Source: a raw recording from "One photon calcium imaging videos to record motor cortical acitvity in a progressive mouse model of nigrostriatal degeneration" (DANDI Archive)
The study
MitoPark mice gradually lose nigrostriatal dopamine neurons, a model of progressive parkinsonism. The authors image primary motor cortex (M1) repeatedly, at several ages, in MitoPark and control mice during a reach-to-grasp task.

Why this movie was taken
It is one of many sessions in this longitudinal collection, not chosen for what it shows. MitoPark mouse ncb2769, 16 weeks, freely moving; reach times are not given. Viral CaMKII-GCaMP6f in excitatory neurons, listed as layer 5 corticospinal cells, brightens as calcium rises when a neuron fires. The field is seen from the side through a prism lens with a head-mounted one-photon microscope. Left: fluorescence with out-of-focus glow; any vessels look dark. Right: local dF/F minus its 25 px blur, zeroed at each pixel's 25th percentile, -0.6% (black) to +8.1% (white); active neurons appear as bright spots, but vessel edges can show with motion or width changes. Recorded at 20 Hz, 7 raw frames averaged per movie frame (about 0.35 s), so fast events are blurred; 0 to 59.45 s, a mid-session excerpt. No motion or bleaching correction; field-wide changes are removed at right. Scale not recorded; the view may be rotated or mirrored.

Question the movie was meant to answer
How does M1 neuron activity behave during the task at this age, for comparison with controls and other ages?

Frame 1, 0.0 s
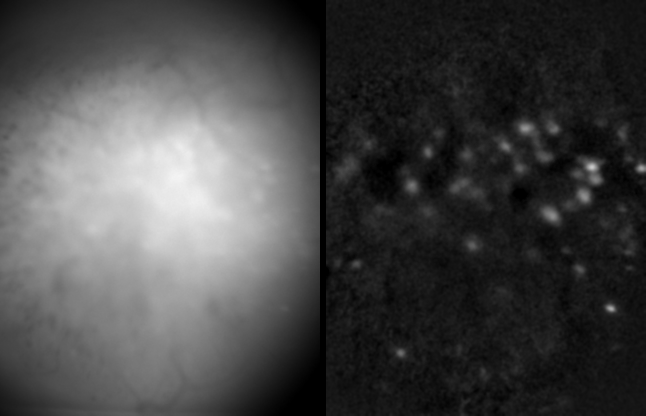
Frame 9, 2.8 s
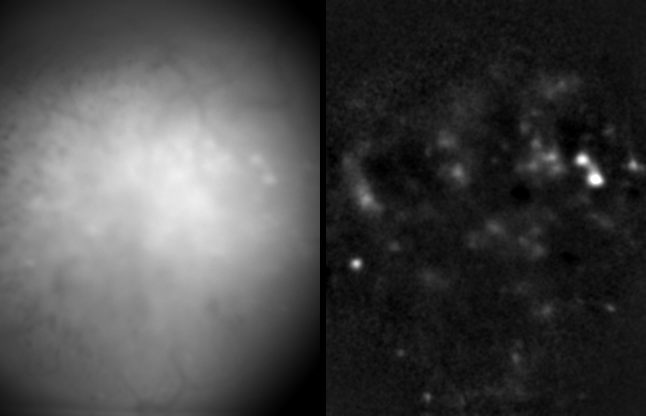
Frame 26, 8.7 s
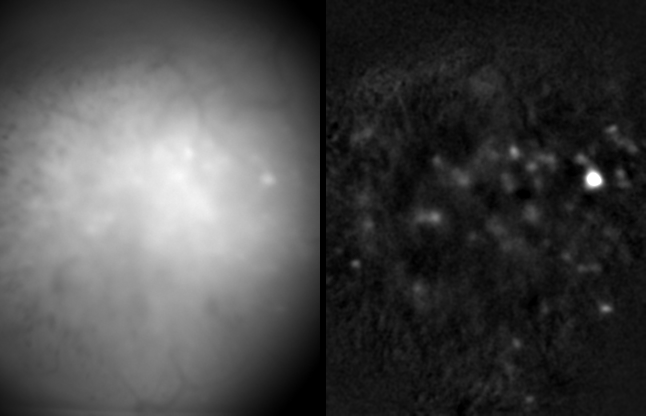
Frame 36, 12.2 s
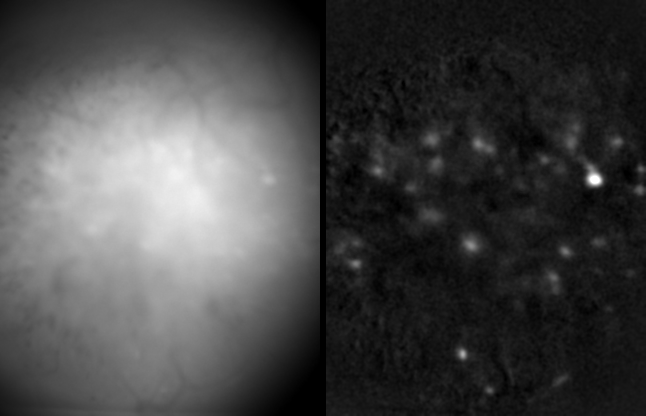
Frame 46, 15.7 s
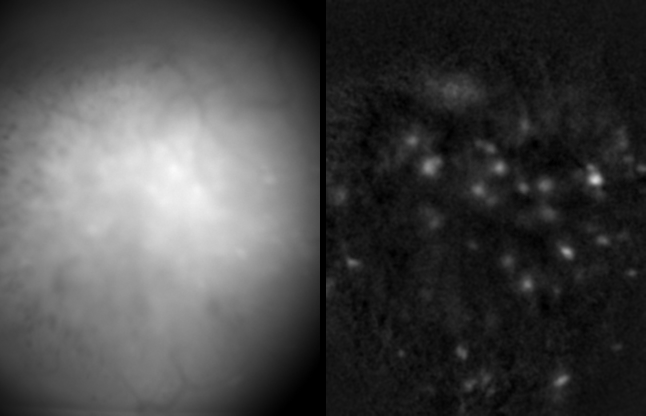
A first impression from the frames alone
A dark, soma-sized spot in the first 10 s marks a neuron that later is among the most persistently active cells. Seen: a compact round spot stays dark at a fixed place from 0.0 s to about 10 s, fades by about 12 to 13 s, and is already dark at 0.0 and 1.4 s when the cells around it are dim. A soma-sized signal sits at essentially that position at 23.8 s and 28.3 to 30.4 s, and again at 37.1 to 42.3 s and 45.8 to 50.7 s, with weaker signal between. The notes explain later dark patches by subtraction of bright surroundings, but that fits poorly here. Inference: because each pixel is zeroed at its 25th percentile, a neuron active for most of the minute has a raised zero, so true silence looks negative. This may be a switch from silence to near-tonic firing, and persistent activity would then be underestimated across the field. A slow focus drift or a displaced vessel could mimic it.

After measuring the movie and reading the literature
Early dark spot is overlapping cells' raised zero
A dark dot early in this brain movie is where the glow of about four neighbouring sources, probably neurons, overlaps: all are quiet at first and then active at different times, so the display sets its zero too high there.

First, the limits. This explains one spot in one of six movies. The whole session, reach times and a true resting level were not available, and whether the cells' order of activity beats chance was not tested.

The reader saw a soma-sized dark spot in the first ten seconds and proposed a neuron, silent early, that later fires almost continuously. The spot is real: at the display floor through frame 30, fading by about 12 s, with an unclipped mean of -1.1%.

The reader was right to doubt the surround explanation. Raw fluorescence around the spot is not raised early, while the spot-to-annulus ratio goes from about 1.027 to 1.05-1.07 later. It is not a vessel, and shifts are small and focus constant. The reader was also right about the raised zero: with a 5th-percentile zero the spot reads +0.08%, whereas the hole at frame 57 stays negative.

What fails is one neuron being enough. About four sources overlap here. One dominates at 14-23 s, the reader's cell at 23-51 s, and two more brighten near the end. All four together predict -1.11% at almost exactly the observed place (data -1.25%). The reader's cell contributes most, since removing it leaves -0.04%, but alone it predicts only -0.01 to -0.25% depending on the model. Injected at 40 quiet positions, the two main cells together were darker than either alone in 40 of 40. The caveat is that the last two sources were added after a two-source model fell short, and the exact split depends on the fit.

The reader's cell is persistently but not tonically active: above 1% in 54-61% of frames after demixing, with large swings. Early quiet means no detectable calcium signal; electrical silence, and that each source is one neuron, are inferences.

The darkness is made by the movie's own processing: a per-pixel percentile zero on a one-minute excerpt. Changing the percentile changes its depth from -0.11% (10th) to -2.48% (50th). Such blobs are rare: four here, one in another MitoPark mouse, none in four other movies, including both controls. All five sit on pixels active at other times, as the rule would produce. Nothing ties this to disease.

The source preprint uses motion correction and CNMF-E, so this display zero does not enter its results. Its 10 s sliding median could attenuate sustained activity; that was not tested. The nearest paper, CNMF-E, already treats overlap in one-photon imaging. I conclude: a display artefact over ordinary activity of overlapping sources.

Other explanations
1. One neuron switching from silence to near-tonic firing is enough (reader's idea), about 6%. For: removing A nearly abolishes the spot; the disc on A stays above 1.1% throughout frames 67-147; in the two-source fit without a constant, A alone gives -0.25%; with a 50th-percentile zero A alone would give -1.39%. Against: at the 25th percentile used, A alone gives -0.01 to -0.25 across four model versions, against -1.25 observed, and an injected A never fell below -0.4 (0 of 40). A fluctuates strongly (about 1.1 to 5%), so it is not tonic.

2. Bright surround subtracted by the blur, about 2%. Against: annulus not raised; the dark hole at frame 57 stays negative (-0.30 to -0.35%) with the p5 zero, so the test recognises surround holes.

3. Vessel, about 0.5%. Against: raw F is brighter at the spot than around it; 83rd percentile of band texture early.

4. Motion or focus, about 1%. Mean shifts are at most 0.34 px per ten frames, with 0.5 px scatter at frames 21-40; sharpness 0.00746-0.00764, texture correlation 0.97-0.997.

5. Active suppression below rest, about 0.5%. The early trace is flat and not below its own 5th percentile, but 60 s cannot define true rest.

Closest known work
Nearest: PMC5871355 (CNMF-E, opened at passages). Same: strong spatial overlap and background fluctuation in microendoscopic data, needing demixing. Different: no percentile-zero dark spot in the passages read. Left as new: only this worked example of overlap raising a percentile zero, a property of the display rather than new biology.

PMC8815790 (TUnCaT, opened at passages): neighbouring sources give false positive transients, unmixed by NMF. Here the effect is a false negative level.

PMC13252005 (source preprint, opened in part): same mice, cells and method; lower CSp event frequency during reaching in MitoPark mice; nothing seen on this spot.

PMC5823956 (FISSA): abstract opening only, not opened.

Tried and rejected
Against my reading: the two-source model alone falls short (-0.64%, or only -0.41% for A+B in the four-source fit) and fails in frames 148-171; without a constant term it gives -1.18% and lets A contribute -0.25%, so the split between sources depends on the model. At q = 10-20 the modelled darkness (-0.06 to -0.61%) roughly follows the data (-0.11 to -0.63%) but the modelled position is several px off at q = 10-15. The extra two sources were added after seeing the two-source misfit. Most other movies show no such blob.

Not possible: whole-session raw F, 20 Hz, reach times, and resting level outside this minute. Not run: chance test of the sequence, and multi-source tests of the other 4 blobs.

Surround, vessel, motion and focus were measured and rejected. No near-identical consecutive frames. The left panel clips at 1331 when cells are bright, so amplitudes rebuilt from it are underestimates there. The 18-week match (registration r = 0.50; 29% and 15% of frames above 1%) is too weak to identify the same cells. Seven searches; those aimed at negative or raised-baseline effects gave no direct precedent. First motion script failed and was rerun.

